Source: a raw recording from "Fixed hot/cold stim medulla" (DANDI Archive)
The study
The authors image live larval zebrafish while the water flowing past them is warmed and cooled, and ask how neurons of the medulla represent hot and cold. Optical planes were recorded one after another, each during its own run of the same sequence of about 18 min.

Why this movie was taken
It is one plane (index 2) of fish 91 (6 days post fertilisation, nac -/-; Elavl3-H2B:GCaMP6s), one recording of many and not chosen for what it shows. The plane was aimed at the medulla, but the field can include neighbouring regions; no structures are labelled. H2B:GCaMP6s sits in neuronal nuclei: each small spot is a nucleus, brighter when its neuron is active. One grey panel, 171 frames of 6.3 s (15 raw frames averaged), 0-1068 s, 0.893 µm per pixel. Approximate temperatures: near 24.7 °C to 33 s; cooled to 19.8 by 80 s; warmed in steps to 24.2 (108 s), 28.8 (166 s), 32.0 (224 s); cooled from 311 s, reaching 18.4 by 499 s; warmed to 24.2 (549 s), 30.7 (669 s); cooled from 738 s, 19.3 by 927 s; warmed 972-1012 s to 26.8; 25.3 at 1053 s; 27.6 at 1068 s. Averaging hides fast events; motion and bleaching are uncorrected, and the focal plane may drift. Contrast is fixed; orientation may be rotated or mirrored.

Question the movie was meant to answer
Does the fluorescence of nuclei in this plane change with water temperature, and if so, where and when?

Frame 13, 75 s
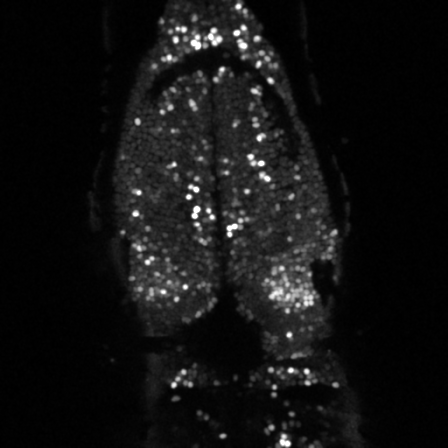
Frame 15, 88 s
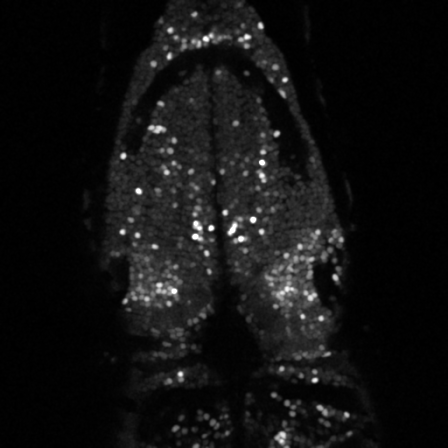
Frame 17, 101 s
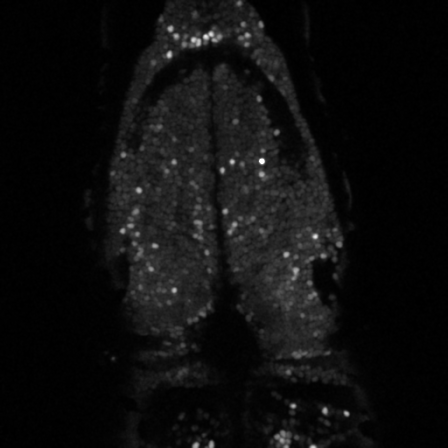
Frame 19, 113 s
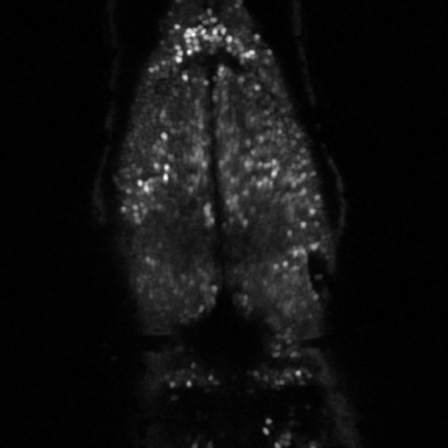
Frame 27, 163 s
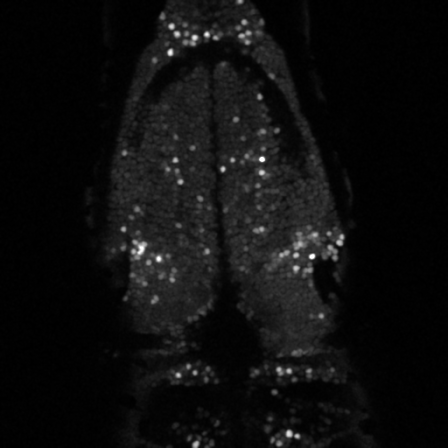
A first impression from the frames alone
The same individual paramedian neurons appear to be reactivated in all three coolings. Seen: when matched layers are compared, the bright paramedian cells repeat almost cell for cell. The constellation at 88 s matches that at 427 s (a group of four in one half, an oblique string and outlying cells in the other). Several cells at 57 s match those at 911 s. The pattern at 452 s closely matches 930-974 s and partly matches 75 s. Inference: the cold group is a fixed set of identified neurons stacked across several depths, not a changing sample. The summary says drift prevents tuning of individual cells, but the drift revisits a few discrete layers, so some cell-level replication is recoverable.

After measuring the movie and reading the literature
A core of cells answers every cooling
In one larval zebrafish whose image drifts in depth, frames matched for depth show that about half to two thirds of the cells beside the hindbrain midline that light up in the cold (14 of 22 and 14 of 25 at two partly overlapping depths) do so in all three coolings and are dark there in warm water.

Tests that could not be run come first: there is no record of behaviour, so the cause of the activity is untested; the paramedian group was not matched in another fish; and matching it to a second plane of this fish was inconclusive.

If cold acts on particular neurons, the same ones should reappear at each cooling. If it raises activity loosely across a pool, membership should change. The plane drifts in depth, so only frames showing the same tissue can be compared. Dim nuclei outside the paramedian band identify depth independently of the bright cells.

The observation holds, in a narrower form. Counting every distinct bright cell, 9 of 19, 14 of 22 and 14 of 25 were bright in all three coolings, where shifted patterns gave at most 3-4. The 9 lie within the 14 of the neighbouring depth, and the other two depths share 7, leaving about 21 core cells. A fourth depth, poorly matched in the third cooling, gives 6 of 21. Pairwise agreement is higher, as at 88 and 427 s (12 of 12), because a smaller set is largely nested in a larger one. So there is a repeatable core and a variable fringe, not one fixed set. Two of the reader's examples, 57-911 s and 75-452 s, are no better than drawing neighbouring nuclei at random. Depth is continuous, not a few discrete layers.

The core is not simply brought into view by drift. In nine depth-matched warm or hot comparisons 0-3 bright cells remained. Followed at fixed depth, the cells are near background above 23.5 °C, apart from slight activity in one hot frame, and rise about tenfold by 19 °C while neighbours change by about a quarter. Clearly different depths share few bright cells; nearby ones share more.

All five other recordings, from three fish in total, show three-cooling recurrence across the field above a local shuffle. That test is weaker: wrong-depth pairs also beat the shuffle in every movie, though with fewer nuclei, and one pair in plane 11 is marginal.

Averaging and clipping could hide or flatten signals but not relocate them to the same nuclei minutes apart.

The nearest paper opened reports a widespread hindbrain calcium surge on stronger cooling of larval zebrafish. What remains here is recurrence of particular cells in mild cold, in one fish; reliable cool-responsive neurons are already known in mouse cortex. The source paper was not located and may well report this. It is a sound, expected result, useful mainly because depth matching recovers single-cell responses from uncorrected drift.

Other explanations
1. Focal-plane artefact (always-bright cells entering view in cold): nine depth-matched warm or hot comparisons show 0-3 bright cells against 12-21 in cold. About 2%. Depth error can still explain some cells missing from one cooling.
2. Chance overlap in a dense group: triple overlaps 9, 14, 14, 6 against null maxima 3, 4, 3, 2. About 2% for the core. The two weak reader pairs do not exclude it on their own.
3. Cold brightening the indicator: neighbours rise by roughly a quarter, the set about tenfold. Under 3%.
4. Non-specific cold calcium surge (Leyden et al. 2022): here mild cold, a subset, spared neighbours. But theirs was also reversible and variable in timing between neurons, and susceptible cells would also recur. About 15%.
5. Cold-evoked swimming or arousal: no tail record. About 15%.
6. A changing sample each time: argued against by the core, but partly true of the fringe.

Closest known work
PMC8996001 (Leyden et al. 2022; opened, passages read), nearest: gradual cooling of larval zebrafish (example to 11 °C) gives a widespread, reversible calcium surge in pretectum and hindbrain. Same: hindbrain calcium rises in cold and falls on rewarming. Different: stronger cold and widespread; the passages read do not test recurrence of the same cells over coolings.
PMC9946826 (mouse cortex temperature coding; opened, passages read): reliable responses to cooling within single neurons. Different animal, region and stimulus.
PMC13742151 (mouse parabrachial cold-responsive subset; not opened, abstract only).
PMC13121368 (opened, passages read): nothing on cold cells in those passages.
Left as new: only the cell-level recurrence in these paramedian hindbrain groups, in one fish.

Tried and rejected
Whole-frame similarity without masking: replaced by masked dim nuclei. All-movie run stopped after one movie; rerun in checks, with the triple-overlap null added in a check. Plane 2 to plane 3 matching: inconclusive, shared depths seen in plane 3 mostly outside cold. Depth as a simple function of temperature: not supported. Cooling/rewarming asymmetry (about 20.3 °C: 53 on rewarming, 185 on cooling in one layer; not evident at 20.6 °C in another, 107 vs 115): not pursued, temperatures are approximate. In the all-movie test two of three warm references are often 12-18 s apart, so they are not independent baselines.
Could processing have made it? Averaging 15 frames can hide brief activity and blur depth, and clipping flattens bright cells, but neither can place bright spots on the same nuclei minutes apart. No projection was used; spliced or repeated frames were not tested separately.

